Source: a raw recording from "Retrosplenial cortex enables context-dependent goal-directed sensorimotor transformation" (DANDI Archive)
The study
Thirsty head-fixed mice lick for water after a brief whisker deflection, rewarded only in one of two alternating background noises; licking after a tone is always rewarded. The authors ask how context changes cortical activity flow from sensation to movement. In some sessions a blue laser targets one cortical site per trial.

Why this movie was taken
It is one of many sessions, a calcium-insensitive and probably no-ChR2 light control. Awake mouse; left dorsal cortex by widefield through the skull; marker tdTomato (line inferred), so changes reflect blood, movement or stray light, not calcium. One dF/F panel, -1.7% (black) to +8.1% (white), per-pixel 25th percentile subtracted, no haemodynamic correction. Anterior right, lateral up, midline at bottom; top right corner is outside the brain. Pixels 27.8 µm, enlarged 2x; 0.1 s per frame (5 raw frames averaged), lightly smoothed; no single cells. Four 5 s trials are joined, so the picture jumps every 5 s. Whisker 1.0 s (pink noise, rewarded; lick ~1.7 s, water); whisker 6.0 s (brown, unrewarded; no lick response); tones 11.0 and 16.0 s (licks ~11.7, ~16.6 s; water). Laser for 1 s from each stimulus: just off left edge (trials 1, 4) or x 61%, y 89% (trials 2, 3). Other movements are unlisted.

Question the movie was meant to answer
Without a calcium signal, does brightness change around stimuli, laser or licking, and where and when?

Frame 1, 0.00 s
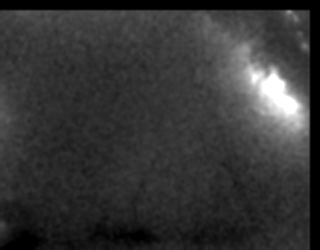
The left dorsal cortex of an awake, thirsty mouse is in the second before a rewarded whisker deflection. Under this skull lie the sensory, motor and frontal areas that could link whisker touch to licking, fed by pial arteries and drained toward the midline sinus. Neurons here carry tdTomato, whose fluorescence does not follow calcium, so spiking cannot brighten it directly. Activity can still show through neurovascular coupling: in other work, active cortex dilates its arterioles within about a second, and the added haemoglobin absorbs light and dims the tissue. Brain movement and stray light also change brightness, often faster. The trials will test how much whisker, tone, laser and licking produce such signals.

At present most of the cortex is near its baseline, with an even, faint signal and no distinct area standing out. The exception is the anterolateral margin, where an intense patch exceeds the +8.1% limit and fades into neighbouring frontal cortex. With no stimulus or laser yet, its size and position against the brain's edge suggest movement or stray light rather than haemodynamics. Tissue along the midline is darker than baseline, probably from more blood in or near the sinus, or a small brain shift.

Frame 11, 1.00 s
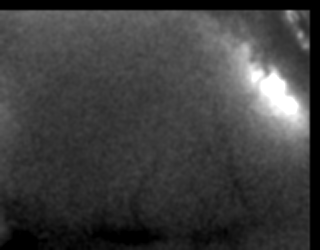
Before any stimulus, the brain probably shifted or tilted slightly under the skull as the mouse made an unlisted movement, then eased only part of the way back. The anterolateral bright patch swells within 0.2 s, is largest around 0.4 s, and is still about twice its starting size at 0.9 s. The dark midline band and a dimming of the whole cortex appear together within the first 0.1 s and lift gradually. Such fast, opposite changes at two edges of the cortex fit displacement better than neurovascular coupling, which needs longer to build and should follow active areas. Blood volume may contribute: thin dark lines, probably pial vessels running toward the midline, sharpen during the swing and fade afterwards.

At 1.0 s, as whisker stimulus and laser begin, the patch abruptly shrinks to near its starting size and spots outside the brain brighten, so this last step is probably the start of a response or of another movement, not a settling. Lateral and posterior cortex had begun to brighten before the laser, so laser light cannot explain all of it. No whisker-cortex response stands out yet.

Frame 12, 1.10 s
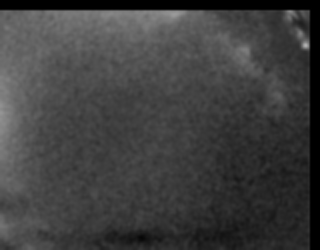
Within about two tenths of a second of the whisker deflection, the brain probably shifted again: the saturated anterolateral patch collapses to a faint trace along the cortical margin, while the dark midline band narrows and lightens. Blood volume cannot plausibly change that much so quickly, so movement remains the best explanation. The mouse may have flinched at the deflection, begun to prepare its lick, or moved by coincidence; licking is still about 0.6 s away. The shrinking already seen at 1.0 s was probably the first step of this collapse, and the brain may have been displaced throughout the first second.

Posterior cortex brightens most at its edge, nearest the laser site, as expected if scattered laser light or tdTomato excited by it adds signal. Lateral cortex also brightens at its far edge, and central cortex lightens a little too, so displacement may contribute to all of them. Whisker cortex shows no separate spot, and a haemodynamic response would hardly have begun.

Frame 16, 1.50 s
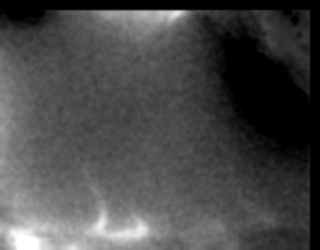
The brain probably keeps shifting or tilting under the skull, now past its baseline position, as the mouse moves or braces before its first lick at about 1.7 s. Anterolateral cortex starts to darken along its margin at 1.2 s and is below the -1.7% limit over a broad area by 1.5 s. Meanwhile the midline band turns bright, reversing the pre-stimulus pattern at both edges. In other work, licking, chewing and the start of running are described as the strongest drivers of brain movement relative to the skull (PMC12119086).

Central cortex, whisker area included, also brightens by about 1% by 1.2 s and holds there. That is too early, and in the wrong direction, for a blood-volume rise, so it probably belongs to the same movement. Branching pial vessels, probably veins joining the midline sinus, brighten without a clear dark twin, so a tilt or focus change, or some venous emptying, may contribute.

The laser is on throughout, yet the posterior glow changes little while these signals grow, so its light alone cannot drive them. The spots outside the brain fade or darken, weakening my scattered-laser explanation for them. Whisker cortex shows no response separate from its surroundings.

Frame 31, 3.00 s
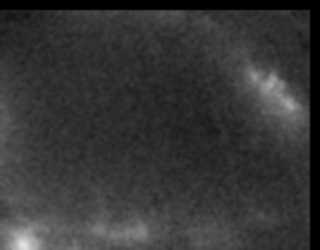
The brain probably moves back and forth under the skull while the mouse licks and drinks. Anterolateral cortex stays dark through 1.8 s, returns almost to baseline at 2.0 s, darkens again at 2.2 s and from 2.5 to 2.8 s with a partial lift between, then turns moderately bright along its margin at 3.0 s. Blood volume cannot plausibly reverse that quickly. A frontal pial vessel gains paired bright and dark edges by 2.5–2.8 s, as a sideways shift would produce. The bright midline vessels fade by 3.0 s, as the margin reverses. Individual licks cannot be matched to these swings.

Central cortex dims more steadily, from about +1.1% at 1.7 s to -0.3% at 2.9 s, without outlining the whisker area. Most of this only cancels the brightening that followed the stimulus and ends near the pre-stimulus level. A widespread rise in blood volume could contribute at this delay, but a brain settling back would give the same fall, so it is weak evidence for blood.

The posterior glow persists at 2.2 and 2.5 s, after the laser is off, so my earlier scattered-light explanation now looks weak.

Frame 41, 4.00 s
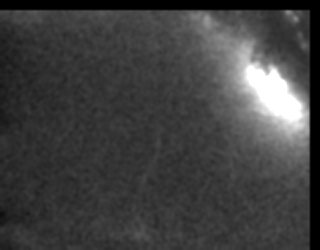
The brain probably keeps moving under the skull after the first licks, with the laser off throughout. The anterolateral margin weakens by 3.2 s, exceeds the +8.1% limit by 3.4–3.5 s, drops at 3.7 s and saturates again by 3.8–4.0 s, too fast for neurovascular coupling. Licking or other body movement could drive this, but neither can be assigned.

The posterior edge brightens with that margin at 3.5 s, yet is dark at 4.0 s while the margin is largest. The midline and posteromedial cortex do not simply fade: they dip at 3.3, 3.7 and 4.0 s and recover between, without becoming the dark band seen before the stimulus. One back-and-forth tilt, as I implied earlier, is therefore too simple; displacement probably has several directions, or blood volume adds to it. The posterior glow and the spots outside the brain both brighten without the laser, so neither requires it.

Central cortex lightens slightly from about 3.5 s. Blood volume falling could explain this, but so could the movement, and whisker cortex remains indistinct.

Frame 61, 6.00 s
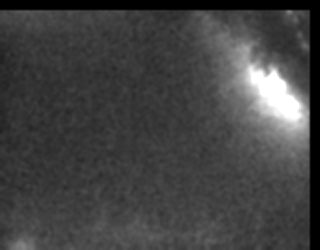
The brain probably keeps shifting slightly under the skull as trial 1 ends, but pial blood may contribute too. By 4.3 s, branching pial vessels and the midline brighten, dip at 4.5 s, brighten again at 4.6–4.8 s and dip at 4.9 s, while the anterolateral patch remains saturated and the posterior edge dark. Earlier, these vessels brightened as that margin darkened, so a single tilt does not link the two. Less blood in the veins, a focus change or another direction of movement could explain the vessels, and the dips about 0.4 s apart suggest a body rhythm such as breathing.

At 5.0 s the recording jumps to trial 2. The vessels fade and the patch shrinks sharply at 5.1 s, a second before any stimulus, so neither change is a response; the patch then regrows by about 5.8 s. Because it precedes both whisker stimuli, it may be the usual waiting posture, bright only against a low baseline, which weakens my claim of displacement throughout the first second.

As the unrewarded deflection and laser begin at 6.0 s, frontal cortex at the medial laser site shows no distinct spot, and whisker cortex none either.

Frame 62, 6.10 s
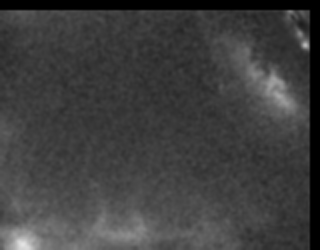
Within about two tenths of a second of the unrewarded whisker deflection, the brain probably shifts again, much as in trial 1. The anterolateral patch falls from saturation to a modest glow, while the midline, its joining vessels and a posteromedial spot brighten. This is too fast for neurovascular coupling. Two such drops at deflection make coincidence less likely. The mouse does not lick in response here, so a flinch to touch, or a lick begun and held back, would fit. In another session of this mouse, recorded without laser, an unanswered deflection left this margin almost steady, so touch does not always move the brain. The laser also begins at both moments, but in a third session laser onset alone, at the off-brain site, left the margin steady twice, so a reaction to light is less likely.

The patch keeps its notched outline in place as it dims, so a small displacement, tilt, focus or stray light fits better than a large sideways slide.

The posterior edge brightens although the laser now targets frontal cortex, further weakening my trial 1 scattered-light reading. The laser site shows only diffuse brightening shared with the midline, and whisker cortex no distinct response. The spots outside the brain brighten too, as at 1.0 s.

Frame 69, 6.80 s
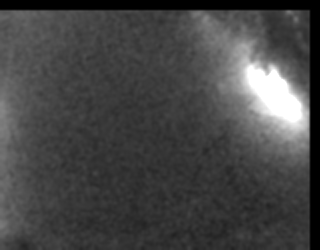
The brain probably completes a brief swing under the skull after the unrewarded deflection and springs back, although the mouse makes no lick response. The anterolateral patch partly recovers at 6.2 s, fades into slight darkness by 6.4 s, returns at 6.5 s and exceeds the limit again by 6.7–6.8 s. The midline, its joining pial vessels and the posteromedial spot peak around 6.2–6.3 s, then fade; the spot turns dark at 6.7 s. This reversal within half a second is too fast for neurovascular coupling.

In trial 1 the anterolateral margin stayed dark until after the first lick. Recovery is earlier here, so preparing to lick may have prolonged that displacement, but two trials with different laser sites cannot show it.

The laser stays on throughout, so steady laser light cannot produce this rise and fall. The medial frontal target returns to baseline and the spots outside the brain fade, weakening my scattered-laser reading of them. Whisker cortex still shows no distinct response, though any blood-volume signal would only be starting.

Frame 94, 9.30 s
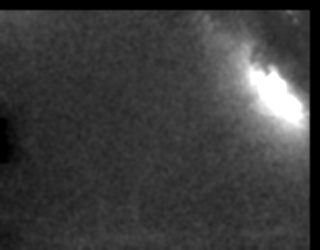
Blood volume probably rises across much of the dorsal cortex after the unrewarded deflection, then falls back. Central and medial cortex dims by roughly 1% after 6.9 s, to about -0.6% from 7.6 to 8.1 s, below its pre-stimulus level, and largely recovers by 8.5–8.9 s. As it reaches the trough, branching pial vessels stand out dark, as fuller vessels absorbing more light would. They turn faintly brighter than the tissue by 8.9 s, perhaps as they empty past baseline. The anterolateral patch stays saturated throughout, so the large displacement seen earlier does not explain this slower change, though a smaller one could hide under the saturation.

Trial 1 ended its brightening at a similar delay, but here the mouse makes no lick response, so licking is probably not required. Touch, a flinch or arousal could drive it; the whisker area is not outlined. The laser's end at 7.0 s cannot alone explain continued dimming and recovery.

A quicker rhythm rides on top. The posteromedial spot and midline dip at about 7.1, 7.7, 8.1, 8.6 and 9.2 s, close to the 2.5 Hz breathing measured in other awake head-fixed mice (PMC6893036), so breathing is possible; a faster heartbeat, undersampled here, is too. The posterior edge loses its glow and stays locally dark from 7.6 s.

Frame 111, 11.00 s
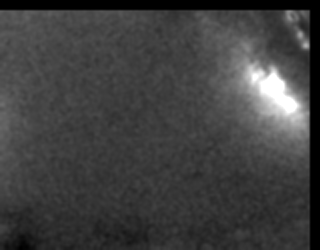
The brain probably makes a small movement before the tone in trial 3, without any stimulus or laser. After a flat spell, the midline, its joining vessels, the posteromedial spot and posterior edge all brighten at 10.8–10.9 s, and the midline and spot fall back below baseline at 11.0 s, too fast for neurovascular coupling. The anterolateral patch shrinks until 10.7 s and partly regrows at 10.8 s. The cortex can thus brighten at the midline spontaneously, without the patch collapsing as it did after each deflection.

Earlier, at 10.1–10.2 s, the tissue dims for a moment, with thin dark pial vessels running toward a dark midline; the tissue recovers by 10.3 s and the vessels fade. Fuller vessels could contribute, but so brief a dip suits breathing or movement better. The recording jumps at 10.0 s, so the difference from trial 2, which ended with a saturated patch and dark posterior edge, is not a response.

The patch exceeds the limit before the stimulus in all three trials, supporting a usual waiting posture. As the tone and laser begin, posterior cortex is already fading and the medial frontal laser site shows no distinct spot. The spots outside the brain are bright at 10.2 s, before the laser, so they do not require laser scatter. Any response to the tone has hardly had time to show.

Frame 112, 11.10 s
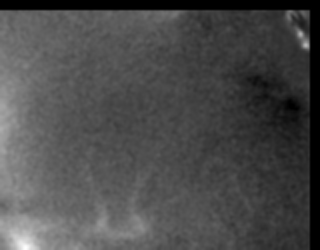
The brain probably jerks under the skull within two tenths of a second of the tone, in the same pattern as after both whisker deflections. The anterolateral patch drops from saturation to below baseline, while the midline, its joining pial vessels, the posterior edge and especially the posteromedial spot brighten. Neurovascular coupling cannot act this fast, and the first lick is still about 0.6 s away.

Because a tone precedes this swing, whisker touch is not required, so my earlier "flinch to touch" was too narrow. A startle, an orienting movement or an early part of the lick response fits better; in other work, sounds evoke startle-like movements in head-fixed mice in under 50 ms (PMC9905016). Laser onset accompanies all three swings, but a laser-free session of this mouse shows the same margin drop after a deflection that it then licked to, so light is not needed for it.

The darkest points lie where the patch was brightest, as a small displacement, tilt, focus or stray light at a fixed edge would give, and against a large sideways slide. Frontal cortex at the laser site shows no distinct spot, and the posterior edge brightens far from it, so direct laser glow explains little.

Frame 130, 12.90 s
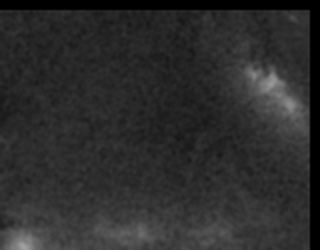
The brain probably moves back and forth under the skull as the mouse prepares to lick and then drinks, closely repeating trial 1. The anterolateral margin is below the -1.7% limit at 11.3–11.7 s, around the first lick, then returns slightly above baseline at 11.9–12.0 s, darkens again at 12.1–12.7 s and brightens by 12.9 s. Trial 2, with this same laser site but no lick response, recovered within 0.7 s. This strengthens the idea that licking or preparing for it prolongs the displacement, though the stimulus differs. The return begins before the laser ends at 12.0 s, so the light's end does not cause it.

The midline and its joining vessels stay brilliant at 12.0 s as the margin reverses, so another movement direction, focus or venous blood probably contributes. A frontal vessel's paired edges at 12.3 s suggest some sideways shift.

Central cortex brightens to about +1.2% within 0.2 s of the tone, holds until 12.0 s, then falls to about -0.2% by 12.9 s. As in trial 1, most of this fall undoes the earlier rise, so it says little about blood. No sensory area is outlined.

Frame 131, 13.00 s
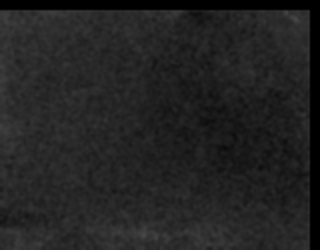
The brain probably snaps back under the skull about two seconds after the tone, while the mouse may still be licking or drinking. In a single 0.1 s step the anterolateral patch vanishes, leaving frontal cortex flat and slightly below baseline. Neurovascular coupling cannot act that fast. No stimulus or laser onset accompanies this drop, and the laser has been off for a second, so the mouse's own movement can apparently produce a fall as quick as those after the stimuli, though from a much dimmer start and less than half as large. The mouse can thus move its brain this way without a new cue.

The posteromedial spot fades together with the patch, whereas it brightened as the patch fell after each of the last two stimuli. The brain is therefore probably moving in a different direction here, or local blood contributes.

Central and frontal cortex stays dim, by up to about 0.7% below baseline, while the margin swings, as a slower, widespread blood-volume rise would. It is darkest frontally, however, where movement effects are also strong, and no sensory area stands out.

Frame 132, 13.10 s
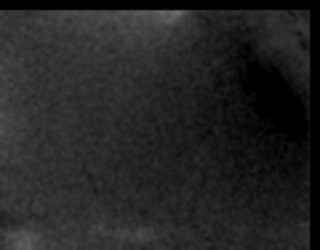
The brain probably keeps swinging under the skull while the mouse may still be licking or drinking. The anterolateral margin drops below the -1.7% limit over a broad area, only 0.2 s after it was bright. The flat frontal cortex at 13.0 s was therefore probably a mid-swing moment, not the return I called "snaps back". No stimulus or laser onset accompanies the swing, so the animal's own movement can produce a full reversal, although the darkened area is only about a third of its extent around the first lick; its true depth is hidden below the limit.

The dark area ends sharply along the brain's outer margin but fades gradually into frontal cortex, and the tissue-free region beyond stays near baseline. That fits displacement or tilt at an edge better than haemodynamics.

The posteromedial spot brightens again as the margin darkens, restoring their opposite relationship and weakening my claim of a different direction. Lateral and posterior cortex also lightens slightly within 0.1 s, so movement contributes to part of the slower dimming I attributed to blood volume.

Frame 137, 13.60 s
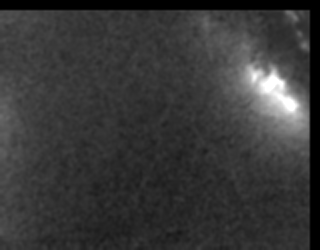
The brain probably swings back under the skull and settles toward its waiting posture, about 2.5 s after the tone, while the mouse may still be licking or drinking. The anterolateral margin goes from below the limit to clearly bright in one 0.1 s step, then climbs more slowly, dipping at 13.5 s and saturating again by 13.6 s. It keeps its notched outline throughout, again favouring tilt, focus or stray light over a large sideways slide.

Other regions follow different schedules. The posteromedial spot stays bright at 13.2-13.3 s alongside the patch, then turns dark with the midline at 13.5 s and recovers, so the opposite relationship I called restored does not hold. The posterior edge is dark at 13.2 s but glows from 13.4 s. Several directions of movement fit best, with the laser off.

Frontal cortex lightens with the first step, so much of its dimming was movement. Central cortex is now near baseline, and no sensory area stands out.

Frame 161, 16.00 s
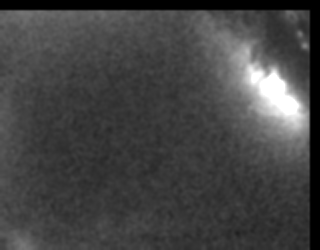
The brain probably keeps tilting as trial 3 ends, going past the waiting posture I thought it was settling into. The anterolateral patch drops out of saturation again at 13.7 s, regrows by 13.9 s and is largest about 14.4 s; a dark midline band appears at 14.3–14.4 s. This opposite pairing matches the pre-stimulus swing of trial 1, but more blood near the sinus could deepen the band. By 14.8 s the patch is smaller, the posterior edge glows and the lateral edge has darkened, so the movement again has more than one direction. The laser is off throughout.

The recording jumps to trial 4 at 15.0 s, so the even cortex at 15.2 s is not a recovery. The patch has now exceeded the limit before the stimulus in all four trials, strengthening the waiting-posture reading. It holds almost constant from 15.0 to 15.9 s and shrinks only at 16.0 s, as the tone begins, as it did at the first deflection.

As the tone and laser begin, lateral cortex and the spots outside the brain are slightly brighter. Those spots were also bright at 14.4 s without laser, so scatter is not required. No sensory area stands out, and a blood response has had no time to develop.

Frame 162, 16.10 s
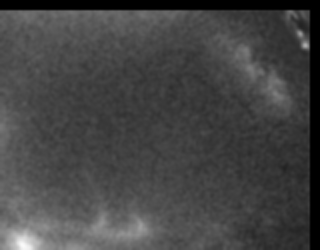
The brain probably jerks under the skull within two tenths of a second of the second tone, as after every earlier stimulus. The anterolateral patch falls from saturation to a faint glow along its whole length, while the midline, the pial vessels joining it and especially the posteromedial spot brighten. Neurovascular coupling cannot act this fast, and the first lick is about 0.6 s away. Four such drops in four trials make coincidence unlikely, and a startle, orienting or lick-preparing movement fits touch and tone alike. Laser onset accompanies all four, but in another session of this mouse two laser-only trials at this same off-brain site left the margin and the spots outside the brain steady, so a reaction to its light is unlikely here.

The glow stays above baseline at this moment, unlike after the first tone, so the faster swing in trial 3 was not simply a property of the tone. The remnant keeps roughly the notched outline, again against a large sideways slide.

The posterior edge brightens only slightly beside the laser site, no more clearly than with the distant frontal laser, so direct laser glow explains little. Central cortex barely changes, and no sensory area stands out.

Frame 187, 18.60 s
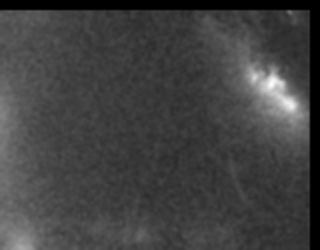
The brain probably rocks under the skull around licking and drinking again, then swings back toward its waiting posture. The anterolateral margin is far below the limit at 16.4–16.7 s, around the first lick, near baseline at 16.9 s, dark again at 17.0–17.2 s, faintly bright at 17.4–17.6 s, dark a third time at 17.7–18.0 s and strongly bright by 18.6 s. All three rewarded trials now show repeated darkening, across touch and tone and both laser sites, whereas the one trial without a lick response recovered early. That strengthens the link to licking or its preparation; the third dip comes well after the laser ends at 17.0 s.

The midline and its joining vessels stay brilliant at 16.9 and 17.4 s as the margin recovers, so a single tilt is still too simple. A frontal vessel's paired edges at 17.4 s suggest some sideways shift.

Central cortex declines only slightly, from about +0.7% just after the tone to near zero at 18.0–18.4 s, and lightens by 18.6 s. Such a small change cannot separate blood volume from movement, and no sensory area is outlined. The posterior edge glows at 18.6 s, so it does not need the laser.

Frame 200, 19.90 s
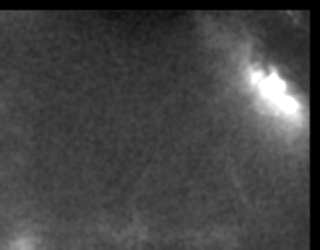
The brain probably returns to its waiting posture about three seconds after the tone, while a quicker movement rides on top. The anterolateral patch changes little from 18.7 to 19.0 s, clearly passes the limit by 19.2 s, peaks near 19.4 s and shrinks slightly, with its notched outline in place. All four trials therefore end with this margin saturated.

Meanwhile the posteromedial spot goes dark at 18.8 s, bright at 19.0 s, dark at 19.2 s, bright by 19.5 s and dims once more at 19.6 s, and the midline and medial frontal cortex dim and lighten with it. These reversals are too fast for neurovascular coupling, and the steady patch shows they are partly separate from the main swing. Their spacing of about 0.4 s matches the dips seen during the quiet end of trial 2, when the mouse gave no lick response, and is near the 2.5 Hz breathing measured in other awake head-fixed mice (PMC6893036). Breathing is therefore a likely source, though licking, chewing or an undersampled heartbeat remain possible.

The posterior glow fades as the lateral edge darkens from 19.0 s and stays dark, so slow displacement or local blood could contribute there. Without laser or a calcium signal, brightness still changes most at the edges, and no sensory area stands out.

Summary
Under the skull of this awake mouse, tdTomato fluorescence cannot follow calcium, so brightness reports mainly brain position, blood and stray light. Before each stimulus the anterolateral margin is saturated, probably marking a waiting posture. Within about 0.2 s of each whisker deflection (1.0, 6.0 s) and tone (11.0, 16.0 s), this margin falls by 4–6% while the midline and joining pial vessels brighten, too fast for neurovascular coupling. The brain probably jerks as the mouse startles, orients or begins to prepare a lick. In the three rewarded trials the margin darkens around the first lick, partly recovers and darkens again, consistent with movement during licking and drinking. Without a lick response, it recovers by 6.7–6.8 s. Central cortex brightens by up to about 1% at once in trials 1 and 3, and its later dimming there mostly undoes this. Only trial 2 dims clearly below its pre-stimulus level, from 7.6 to 8.1 s, with dark vessels, as a widespread blood-volume rise would give. A rhythm of about 2 per second, perhaps breathing, modulates the midline. All trials end with the margin saturated.

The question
Yes for whether, where and when; only partly for why. Brightness clearly changes without a calcium signal: most strongly at the anterolateral margin, also at the midline, pial vessels and posterior edge, within 0.2 s of all four stimuli and around licking. Similar swings without a new stimulus or laser (10.9, 13.0–13.6 s) show that neither is required. Slower central dimming (7.6–8.1 s) suggests blood volume, without outlining whisker cortex. No distinct glow appears at the medial frontal laser site, and the posterior glow also occurs with the laser off, so direct laser light explains little. In other sessions of this mouse, two laser-only trials at the off-brain site left the margin steady, and a deflection without laser, followed by a lick, produced the same drop; a reaction to the light is therefore unlikely, though the frontal site was not tested alone. Four trials without movement or blood measurements cannot separate the remaining causes.

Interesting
1. The brain may move before licking begins: the margin drops after touch and tone alike, about half a second before the first lick. In a laser-free session of this mouse, an unanswered deflection gave no drop and one followed by a lick did, so the start of a response may matter more than a startle to touch. Trial 2 here, with a brief drop and no lick, might be a response held back. I am confident of the drop, moderately of brain movement, unsure of startle versus lick preparation. Many hit and miss trials with face video and imaging of skull and brain landmarks could separate these.

2. Widespread vascular filling may follow a stimulus without a lick response. Central cortex dims and pial vessels darken around 7.6 s, then turn bright by 8.9 s, while the margin stays saturated. This could reflect arousal or an unlisted movement. I am moderately sure of blood, unsure of its trigger, since one trial shows it. Two-wavelength reflectance imaging with pupil and whisker tracking, over many trials, would test it.

3. The posteromedial spot and midline dip about every 0.4–0.6 s, both in quiet periods (7.1–9.7 s) and late after licking (18.4–19.6 s), without matching reversals of the margin. Breathing, near 2.5 Hz in other awake head-fixed mice (PMC6893036), might rock the brain or change venous pressure near the sinus. I am confident of the rhythm, unsure of its cause, because faster licking or heartbeat would be undersampled at ten frames per second. Jaw, breathing and pulse recordings with faster imaging could show which rhythm matches.

